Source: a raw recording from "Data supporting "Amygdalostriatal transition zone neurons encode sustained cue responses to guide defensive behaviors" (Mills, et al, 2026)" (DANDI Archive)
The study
The amygdalostriatal transition zone (ASt) lies between the amygdala and the tail of the striatum and contains neurons expressing the dopamine receptor genes Drd1a or Drd2. The authors imaged either population in freely moving mice, in a reward/shock tone task or contextual fear conditioning, to ask how these neurons represent threat and reward cues and how this relates to defensive behaviour.

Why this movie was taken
It is one of many recordings, not chosen for what it shows. Male Drd1a-Cre mouse K035 is in the unconditioned (control) context on day 4; the same mouse was also recorded in the fear-conditioned context. A one-photon head-mounted Miniscope images a calcium indicator (type not given) that brightens when a neuron is active. Left: fluorescence, mostly out-of-focus glow. Right: local change from each pixel's baseline, smoothed, with diffuse background subtracted; active cells are bright spots, paired light and dark edges residual motion. Five raw frames are averaged per frame, about 0.34 s apart, for 59.58 s, starting 506 s into the recording. The authors motion-corrected it. Scale not recorded; no stimuli logged; behaviour not shown.

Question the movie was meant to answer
Which Drd1a-expressing ASt neurons, if any, change their calcium signal in the control context, when, and for how long?

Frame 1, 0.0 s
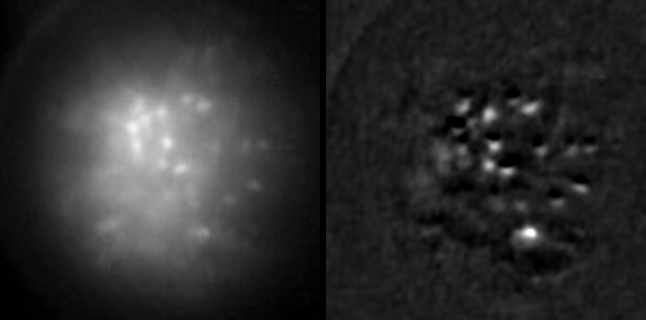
The neurons here are Drd1a-expressing cells of the amygdalostriatal transition zone. Elsewhere in striatum, D1 neurons are mostly GABAergic projection cells that rest at hyperpolarised potentials and fire sparsely, when convergent excitatory inputs depolarise them together; D1 receptors, acting through Gs-family proteins and PKA, make them more responsive to that drive. Firing admits calcium through voltage-gated channels, and the indicator reports it as a quick rise and slower decay, so it tracks bursts rather than single spikes. With no logged stimuli, the recording asks which cells become active spontaneously in a control context, and for how long.

At this moment one neuron near the lower edge of the cell cluster probably has raised calcium: it is the strongest local increase and lacks the matching dark edge a shifted cell would leave. Its rise predates the clip, so its onset is unknown. A few cells in the upper part of the cluster and one in its middle are probably raised too, by more than the tissue's offset accounts for, though less securely. Many others pair a bright side with a dark side in the same direction, which points to the tissue sitting slightly off its baseline position rather than shared firing. About two dozen somata or fewer stand out from the glow of out-of-focus cells and neuropil; steady brightness in the raw image may reflect indicator level or depth, not activity.

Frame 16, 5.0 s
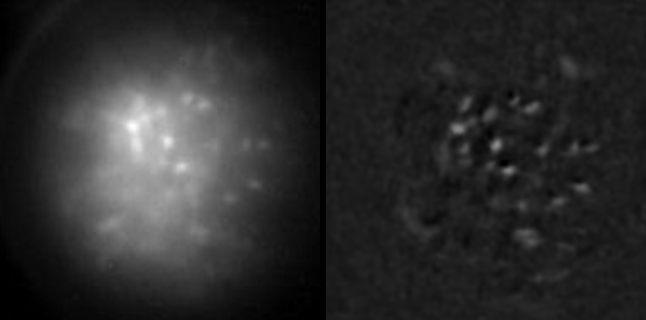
Several D1 neurons are clearing calcium from bursts before the clip, while one fires anew; nothing suggests that the whole population rises together. The lower neuron's signal falls steeply, to half within about 1.5 s, and leaves only a weak remnant at 5 s. It dims in the raw fluorescence too, which supports the earlier reading of real activity. The central cell and at least three cells along the upper cluster also fade over about 2–6 s, faster or further than the small tissue movement explains, so some of their calcium signal is probably real. Meanwhile a neuron at the bright upper-left core of the cluster goes from below baseline to a peak near 1.3–1.7 s, halves by about 4 s and is still somewhat raised at 5 s. That fast rise and slow fall fits a brief burst, with pumps, buffers and indicator unbinding setting the tail, though a few later spikes could prolong it.

A blurrier source beyond the upper right of the cluster appears by 0.7 s and fades slowly; it is probably an out-of-focus cell. The faint strand below it could be a dendrite or a vessel edge. A dimmer source above the cluster appears briefly near 4 s.

The paired edges elsewhere weaken together by 5 s, so the tissue has probably moved back toward its baseline position; the other somata need not have changed firing.

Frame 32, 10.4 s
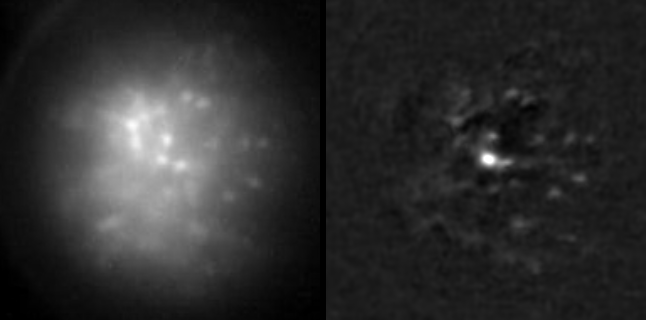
One D1 neuron in the middle of the cluster has just fired strongly, almost certainly a burst. It is indistinguishable from background at 9.4 s, yet by 10.4 s it is the strongest source of this interval and appears as a new soma in the raw fluorescence, between two steadily bright neighbours. Movement could not create a cell there, so calcium entry is the better reading. Synchronous excitatory input probably pushed this cell to threshold; its neighbours show no comparable rise. The short streak beside it overlaps an adjacent soma and may be displacement, and the dark surround is not evidence of inhibition, since background subtraction and motion can produce it.

Earlier activity is weaker: a diffuse glow left of the cluster peaks near 6.1 s and is mostly gone by 7.7 s, perhaps from deeper cells or neuropil, while the out-of-focus upper-right source fades. A faint source to the right in the cluster rises and falls between about 8.4 and 9.8 s, while the tissue lies near its baseline position, so it is probably a brief, weak event in another cell.

The tissue had not settled at 5 s as I suggested: paired edges strengthen again at 6.7–7.7 s, then weaken by 9.4 s.

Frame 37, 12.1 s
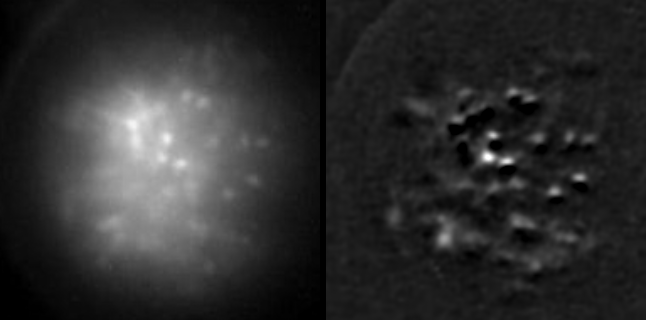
The central D1 neuron is past its peak and clearing calcium: its signal stays high through about 11.1 s, then shrinks, and its soma dims in the raw fluorescence, yet it remains above baseline at 12.1 s. A slow tail of this kind fits calcium extrusion and indicator unbinding after a burst, perhaps stretched by a few later spikes. The streak beside it now has a dark partner, supporting displacement of the adjacent soma.

As it declines, a second source becomes active at the lower left of the field, emerging by 11.4 s and peaking near 11.8 s. A faint new spot appears there in the raw image and no matching dark edge accompanies it, so another neuron probably fired, slightly out of focus. A third, blurred source at the far left margin is just rising at 12.1 s. Cells are again starting one after another rather than together.

The upper-left patch that appears at 11.4 s has dark flanks and is less certain. By 12.1 s most somata carry bright upper and dark lower edges, and the field rim shows too, so the tissue has shifted; that is not population firing.

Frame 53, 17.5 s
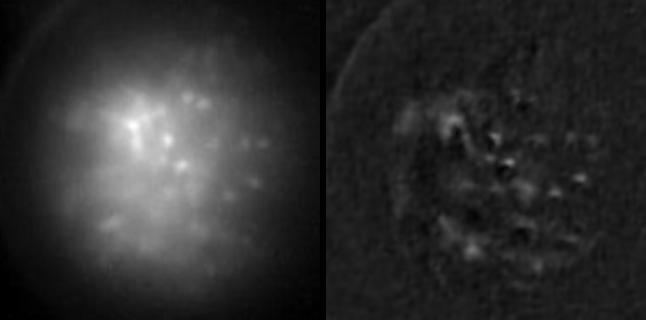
The central D1 neuron has finished most of its calcium transient. Its signal halves about 3 s after the peak, is a faint remnant by 15.8 s, and by 17.5 s its soma has sunk back into the glow of the raw fluorescence. That makes about six seconds from peak to near baseline, without a clear second rise, which fits one burst followed by slow extrusion and indicator unbinding. The lower-left neuron clears somewhat faster, halving in about 2 s and nearly gone by 16 s, although displaced edges hide its tail.

Other cells fire meanwhile. The blurred far-left source peaks near 12.5 s and fades over about five seconds. A source on the left flank of the upper-left core rises to a peak near 13.1 s and then fades while the tissue stays displaced, so calcium entry explains it better than movement alone. A source right of centre rises quickly at 16.2 s and is fading by 17.5 s. The upper-left core brightens at 16.5–17.2 s, perhaps the core neuron itself or a cell just beside it. Between 16.5 and 17.5 s a compact source appears a little beyond the lower-left neuron, too far away to be the same cell displaced, so a different neuron probably fired.

Paired edges dominate from 12.5 to 15.1 s, drop at 15.8 s, return at 16.5 s, then weaken: the tissue is moving, and weak events could be hidden meanwhile.

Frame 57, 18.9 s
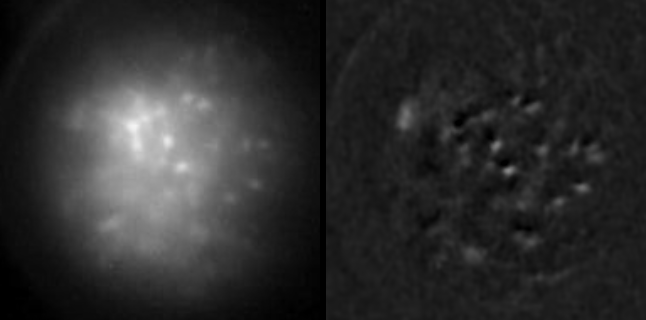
Few D1 neurons show convincing activity here, and a reversal in tissue position helps separate them from displaced cells. The paired edges nearly vanish at 18.2 s, then return by 18.5 s with bright and dark sides roughly swapped, so the tissue has passed through its baseline position. Three sources persist across that reversal. The compact lower-left neuron stays in place but dims steadily, as expected if its burst has ended and calcium is being cleared. The patch at the cluster's far upper-left edge holds its signal and becomes more distinct, so calcium there probably remains raised, perhaps through continued firing. A source at the right edge emerges by 17.8 s, peaks near 18.2 s when the paired edges are weakest, and is easing by 18.9 s; another neuron has probably fired briefly.

The signal at the upper-left core fades steadily and gives way to a dark edge by about 18.9 s. Part of it stayed in place through the 18.2 s crossing, so a short calcium event has probably ended there, with displacement adding to the change. The diffuse signal right of centre fades.

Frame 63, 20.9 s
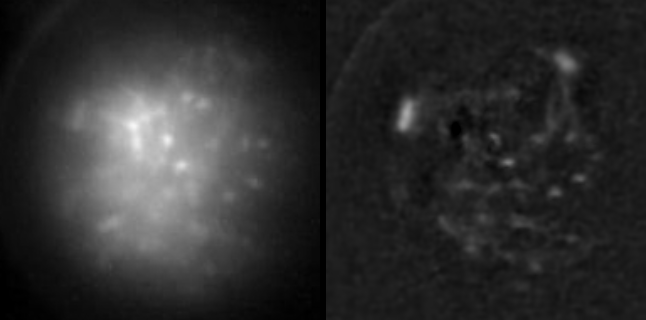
The far upper-left D1 source is building up calcium rather than clearing it, so it is probably firing repeatedly, each burst adding to calcium not yet extruded. Its signal climbs from 18.9 s to about 20.2 s and then stays high, and it becomes more distinct in the raw fluorescence while the paired edges around it weaken, so displacement cannot explain the rise.

A second source beyond the upper right of the cluster switches on by 20.5 s and strengthens by 20.9 s. It lies about where the blurred source faded early in the clip, so the same cell may be active again. The forked strand below it brightens with it, which favours dendrites filling with calcium, although vessel edges remain possible as movement returns at 20.9 s.

The lower-left neuron is nearly back to baseline. The right-edge neuron has also cleared most of its calcium, about three seconds after its peak, which makes it one of the briefer events so far. The persistent dark spot over a bright soma could be reduced calcium, but does not establish inhibition.

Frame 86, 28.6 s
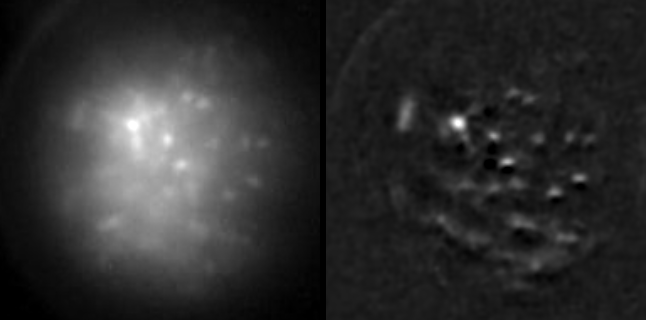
The D1 neuron at the bright upper-left core of the cluster has fired strongly, probably in a burst or series of bursts. It sits below baseline through 24.9 s, then becomes the strongest source by 27.3 s and remains so at 28.6 s. Its soma also brightens in the raw fluorescence, well beyond its neighbours, so displacement cannot account for it. It lies where a neuron fired near 1.7 s, so it is probably the same cell, and its earlier dark spot is better read as a quiet phase relative to its own baseline than as inhibition. The streak below it at 27.3 s could be a filling dendrite, but displaced edges overlap it.

Before this, five other cells started within about two seconds of each other. A blurred low source peaks near 21.3 s, a right-edge neuron near 21.9 s and one at the cluster's upper edge near 22.2 s. A cell on the left flank of the core then becomes the strongest source at 23.2–23.6 s, and the right-edge neuron that fired near 18 s fires again by 23.6 s. The low and right-hand sources fade within a few seconds, the left-flank and upper ones more slowly. The upper-right source clears by about 27 s, its strand far sooner, which leaves the strand's dendritic origin unsettled. The far upper-left cell declines but stays raised, making its event over ten seconds long.

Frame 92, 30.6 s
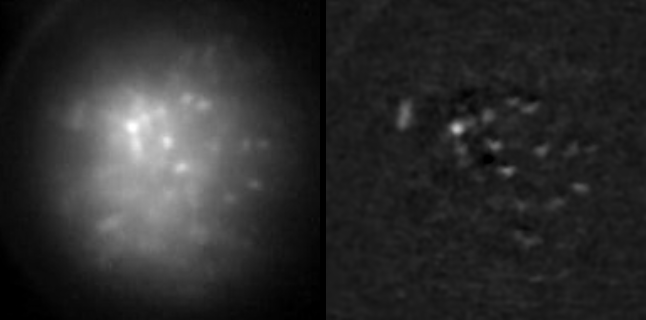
Only two D1 neurons clearly hold raised calcium now, while most of the population is near its own baseline. The tissue crosses its baseline position at about 30.3 s, where the paired edges almost vanish, and by 30.6 s they return with largely opposite polarity. Through that crossing the upper-left core neuron stays the strongest source. Its signal weakens gradually from about 29.3 s, so calcium is probably being cleared after its burst, perhaps slowed by some continued firing. The far upper-left neuron also persists and dims only slightly, extending its event.

The streak below the core neuron survives faintly at 30.3 s, which modestly favours a filling process, but its shape keeps changing and a neighbouring cell remains possible.

A dark spot mid-cluster also outlasts the crossing, so displacement alone cannot explain it. It may be a cell quieter than its own baseline, possibly the central neuron that fired earlier; this is not evidence of inhibition. The faint spot to the core's upper right at 30.6 s is too entangled with returning motion to call a new event.

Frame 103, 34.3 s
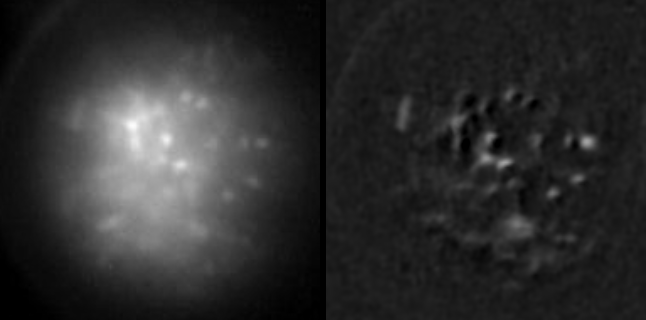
A D1 neuron at the right edge of the cluster has become active, probably through a burst with further spikes. Its signal emerges at 32.0 s, climbs to a peak near 33.0 s and is still high at 34.3 s, and its soma brightens in the raw fluorescence. It rises while the displaced edges elsewhere stay weak and steady, so movement does not explain it.

The upper-left core neuron meanwhile keeps clearing calcium: its signal falls gradually through 33.7 s, and by 34.3 s it cannot be separated from displaced edges. The far upper-left cell dims slowly but remains above baseline, extending its event past fifteen seconds.

Between 33.7 and 34.3 s the tissue shifts abruptly, and paired edges and the field rim reappear. A diffuse patch low in the cluster could be out-of-focus activity, and the mid-cluster dark spot turns bright, perhaps from renewed firing of the central neuron. Both changes coincide with the shift, so neither is yet a secure event.

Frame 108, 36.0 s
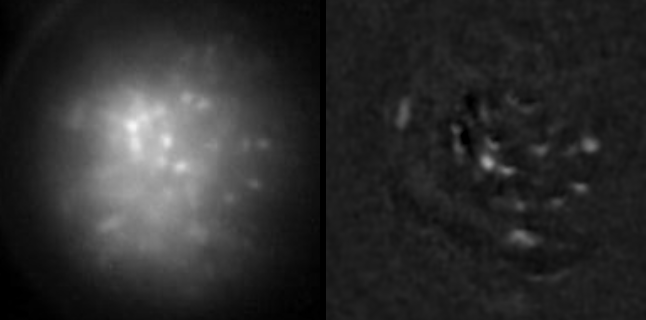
The central D1 neuron has fired again, about 24 s after its first burst, so the rise I left open at 34.3 s now looks like real activity. Its signal jumps between 34.3 and 34.7 s, stays near its peak at 35.0 s, then eases while remaining clearly raised at 36.0 s. Its soma also brightens in the raw fluorescence between its two bright neighbours, and its signal persists as surrounding edges change direction. Another round of convergent excitatory input probably drove it; the slow decline fits calcium clearance, possibly with some further spikes. The adjacent streak may still be its displaced neighbour.

The right-edge neuron dims only gradually, so its calcium outlasts the shift. The low diffuse patch persists too, making out-of-focus activity more likely, but its changing shape and position still include movement. The far upper-left cell remains raised. The upper-left core shows mainly dark areas and displaced edges, giving no sign of renewed firing.

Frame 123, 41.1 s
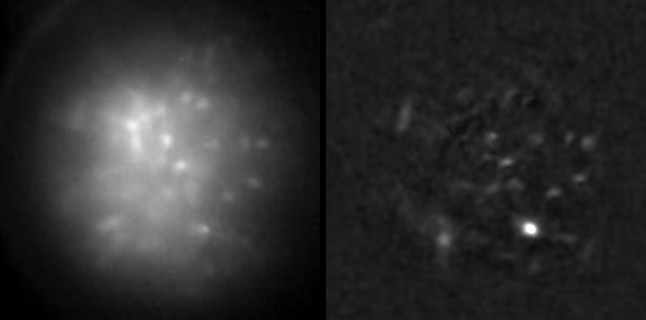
A D1 neuron low in the cluster has just fired strongly, probably in a burst. It is barely above background at 39.4 s, is the strongest source by 40.4 s, and stays bright at 41.1 s while the displaced edges fade; a compact soma also appears in the raw fluorescence. It lies at the position of the lower neuron that was active as the clip began, so the same cell has probably fired again. The diffuse low patch is centred to one side of it and had been fading for several seconds, so it was probably a different, deeper source.

Other neurons fired shortly before it, in turn. The right-edge cell active near 18 and 23.6 s has a third brief event, peaking near 37.2 s beside its fading right-edge neighbour. The upper-left core neuron brightens at 37.7–38.0 s and is largely lost among displaced edges by 39.4 s, a weaker event than its earlier bursts. A lower-left neuron appears by 38.4 s, peaks near 38.7–39.0 s and is now clearing calcium; it is probably the cell that fired near 11.8 s.

The central neuron returns near baseline about five seconds after its peak, much like its first event. The right-edge neuron that peaked near 33 s fades too. The far upper-left signal persists past twenty seconds, implying sustained firing or perhaps a slow local baseline change.

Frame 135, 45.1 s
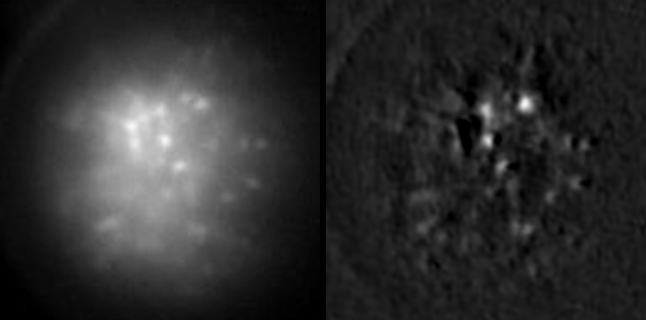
The D1 neuron at the upper-right edge of the cluster has probably fired a burst. It shows little sign of activity at 43.8 s, stands out by 44.4 s and stays strong at 45.1 s; its soma also brightens in the raw fluorescence, and its signal survives a change in edge direction around it. It sits where the upper-edge neuron fired near 22 s, so this is probably a second event in the same cell. A forked strand above it appears at the same time, perhaps its dendrites filling with calcium, but dark flanks leave vessel edges or movement possible.

The low neuron meanwhile clears calcium, falling steadily from 41.1 s to a weak remnant by 45.1 s, as expected after one burst. The lower-left neuron is essentially back to baseline by 43.8 s. A diffuse source left of the cluster peaks near 42.4 s and is gone by 43.8 s, probably out-of-focus activity. The far upper-left signal fades and is barely separable at 45.1 s, possibly ending its event of about 25 s.

At 45.1 s a sideways shift gives many somata bright and dark flanks. Of the new spots beside the dark upper-left core, the upper one exceeds what that shift explains and is probably a neuron starting to fire; the lower one is not a secure event, nor is the core's darkness evidence of inhibition.

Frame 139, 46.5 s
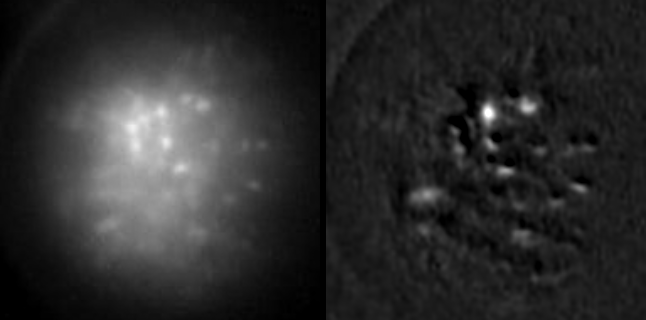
A D1 neuron just to the right of the upper-left core has fired, probably in a burst. Its signal climbs within about a second to a plateau at 45.4–45.8 s and stays the strongest through 46.5 s, while its soma stands out more in the raw fluorescence. It holds its position as the displaced edges turn from sideways to vertical. The spot below it shrinks and changes shape with that turn, so it is better explained by displacement of a steadily bright soma.

A broad, elongated source at the lower left rises over the same second, then levels off. It survives the turn too, so calcium has probably risen there, perhaps in an out-of-focus cell or in neurites; it lies where a diffuse source peaked near 42.4 s, so it may be the same cell's second event. The overlap with the first neuron's rise could be shared input or chance.

The upper-right neuron is dimming as it clears calcium. The strand above it fades as the edges turn, which weakens the case for dendritic filling.

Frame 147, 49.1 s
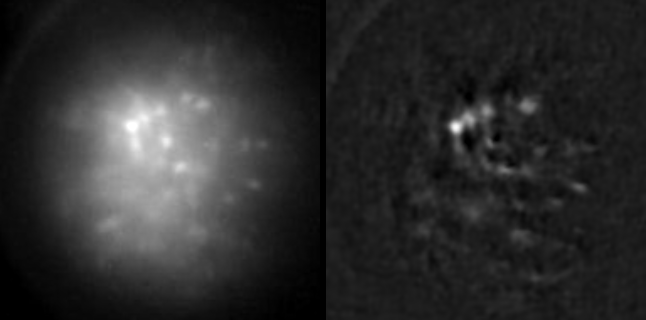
The upper-left core D1 neuron has fired again, probably in a burst. It is dark or edge-like at 46.8 s, matches its bright right-hand neighbour by 47.5 s, and is the strongest source from 47.8 s, as its soma brightens sharply in the raw fluorescence. It remains strongest through 48.8 s as the displaced edges around it fade, so movement cannot explain the rise. This is at least its fourth event, after those near 1.7, 27.3 and 37.7 s; the last two gaps are about ten seconds, but the first is far longer, so no rhythm is shown. Its earlier darkness again fits a quiet phase or displacement rather than inhibition.

Its neighbour to the right is clearing calcium, having peaked before the core neuron rose, so the two fired in sequence rather than together. The upper-right neuron dims more slowly. The broad lower-left source is nearly gone by 48.8 s, making its event only a few seconds long.

At 49.1 s a spot appears between the core neuron and its neighbour. All three stay separate once the small shift is allowed for, so a third cell has probably begun to fire.

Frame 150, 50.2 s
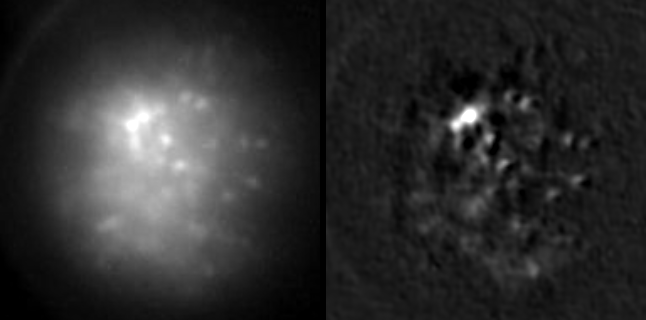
A third D1 neuron in the upper-left group has fired, probably in a burst or several in quick succession. It lies between the core neuron and that neuron's right-hand neighbour. Its signal starts at 49.1 s, climbs to overtake the core neuron by 49.8 s and is still very strong at 50.2 s, while a distinct soma brightens in the raw fluorescence. The neighbour and this cell were both visible at 49.1 s, so it is not simply the neighbour shifted. Three adjacent cells have thus become active in turn within about five seconds; shared local input is possible, but so is chance.

The core neuron dims slightly as it begins clearing calcium. The neighbour and the upper-right neuron fade, but a sideways shift exaggerates their loss. A diffuse source lower in the cluster strengthens and persists, perhaps out-of-focus activity. A small spot near the bottom emerges by 49.8 s; it brightens whenever the tissue shifts this way, so it is probably displacement rather than firing.

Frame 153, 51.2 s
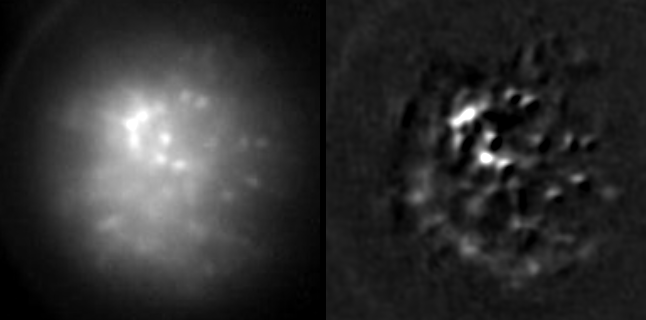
The central D1 neuron is firing again, its third rise of the clip, about 16 s after the second began; 24 s separated the first two. Its signal is barely visible at 50.2 s, grows through 50.8 s and is still climbing at 51.2 s, while its soma reappears in the raw fluorescence between its two steady neighbours. Those neighbours show bright and dark flanks, as displaced cells do, whereas this cell has no matching dark side, so calcium entry explains it better. The unequal gaps suggest irregular input-driven bursts rather than a rhythm.

The third upper-left neuron stays near its peak, though the display saturates there and could hide an early decline. The core neuron seems to merge with it and strengthen slightly, but the tissue is shifting that way, so renewed firing is not shown.

Blurred sources also rise at the left and lower margins. The compact one at the lower margin lies where a neuron fired near 17 s and climbs steadily, so the same cell is probably active again. The left-margin source is less certain. The small bottom spot persists only with the shift.

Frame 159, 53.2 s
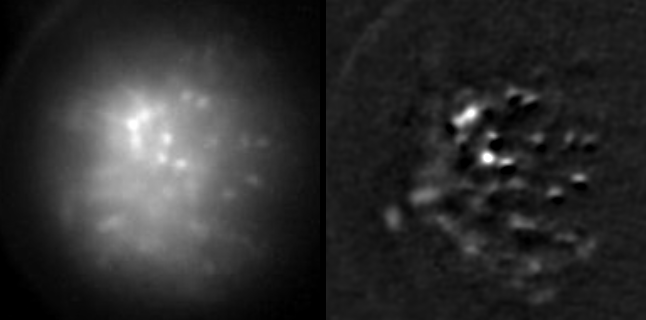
The central D1 neuron's third burst is now well supported, and its calcium is beginning to clear. Its signal peaks near 51.5–51.8 s, then shrinks slowly but remains the strongest at 53.2 s, holding its position while the displaced edges turn from sideways to vertical. The paired upper-left neurons also dim only gradually; the core cell stays visible through that turn, but nothing shows that it fired again.

Two sources at the left margin probably became active in turn. The first sharpens out of the diffuse glow by 52.2 s, is strongest near 52.5 s and then eases; it overlaps the source active near 42.4 and 45.8 s. The second, farther out, is absent at 52.5 s, faint at 52.8 s and clear at 53.2 s, where a blurred source also peaked near 12.5 s. The edges barely change over that second and neither source has a matching dark side, so calcium entry is likelier than displacement. Their blurred outlines suggest out-of-focus cells, or perhaps neurites. At the lower margin, the compact neuron peaks near 51.5 s and declines slowly in place, while the other signals there change shape with the edges and are probably displacement.

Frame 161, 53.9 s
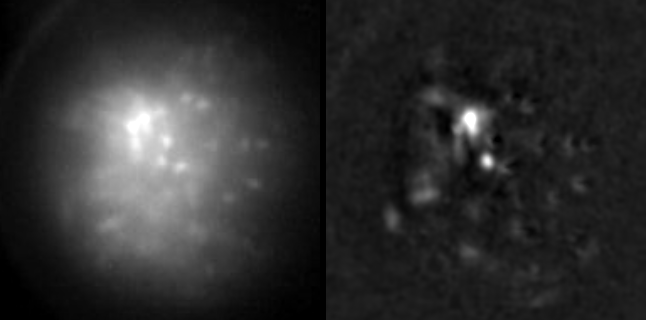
Calcium has risen again at the third upper-left D1 neuron, lying between the core cell and its right-hand neighbour, or in a cell pressed against it, before the burst at about 50 s has cleared. The signal grows from 53.5 s to become the strongest by 53.9 s, and brightens in the raw fluorescence. The added signal is centred on that cell's lower side; because the cell itself is already at the top of the display range, a second burst and a separate adjacent cell cannot be told apart. Displaced edges elsewhere are collapsing as the tissue nears its baseline position, so movement is unlikely to account for the whole rise. The core cell itself weakens. A streak below it reappears, perhaps a process or another cell. A faint patch emerges just beyond the group's upper left; it lies well inside the long-lasting far upper-left source and is probably another, out-of-focus source.

The central neuron keeps clearing calcium slowly. Both left-margin sources outlast the vanishing edges, which strengthens the case for calcium entry there. Of the lower-margin signals, the compact neuron persists while most of the rest fade, so those were probably displacement.

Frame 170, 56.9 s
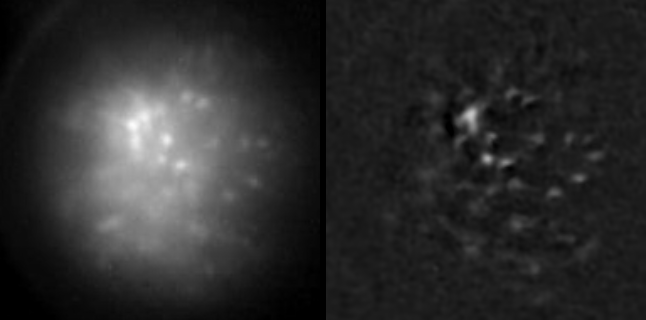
The active D1 neurons are now mostly clearing calcium, with one brief new event. The third upper-left neuron, or the pair there, stays near its peak until about 55.2 s, then falls clearly by 56.6 s, and the soma dims in the raw fluorescence. That fits the end of its activity, with pumps and indicator unbinding setting the decline. The central neuron also shrinks steadily but is still visible at 56.9 s, about five seconds after its peak; it halved in about 2.4 s, no slower than after its first burst, and looks prolonged only because it started brighter.

The right-edge neuron that fired near 18, 23.6 and 37 s fires again, weakly, rising from 55.5 s to a peak near 56.2 s, just as the paired edges are vanishing, so displacement does not explain it.

Both left-margin sources fade over about two seconds and are nearly gone by 56.6 s, so their events were brief. The patch beyond the group's upper left fades too, after about three seconds.

The streak below the core cell strengthens and collapses with the displaced edges, so displacement now explains it better than a filling process. The edges nearly vanish at 56.6 s, then return at 56.9 s with bright upper sides, so the other spots appearing across the right side are not population firing.

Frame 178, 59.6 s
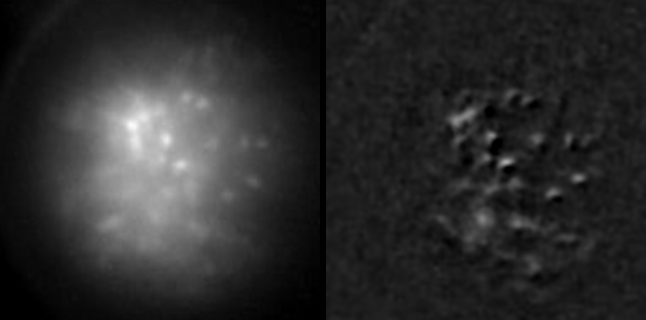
A blurred D1 source low in the cluster has probably just become active, most likely an out-of-focus neuron after a brief burst. It is not separable from the background at 58.6 s, appears as a round glow by 59.2 s and is brighter at 59.6 s, although the displaced edges ease over that last step and it has no matching dark side. It lies where a blurred source peaked near 21.3 s, so the same cell may be firing again. The clip ends before any decline, so its duration is unknown.

The central neuron has almost finished clearing calcium, down to a small remnant about eight seconds after its peak, on much the same time course as its first event. The upper-left group keeps some signal as its dark flank switches from one side to the other by 58.6 s, so calcium probably remains raised there; its change of shape is displacement, not new firing.

Over this minute, roughly twenty sources changed, at staggered times and mostly for several seconds, without population-wide activation, and more than half of them probably did so more than once. Without behaviour or logged stimuli, what drove them stays open.

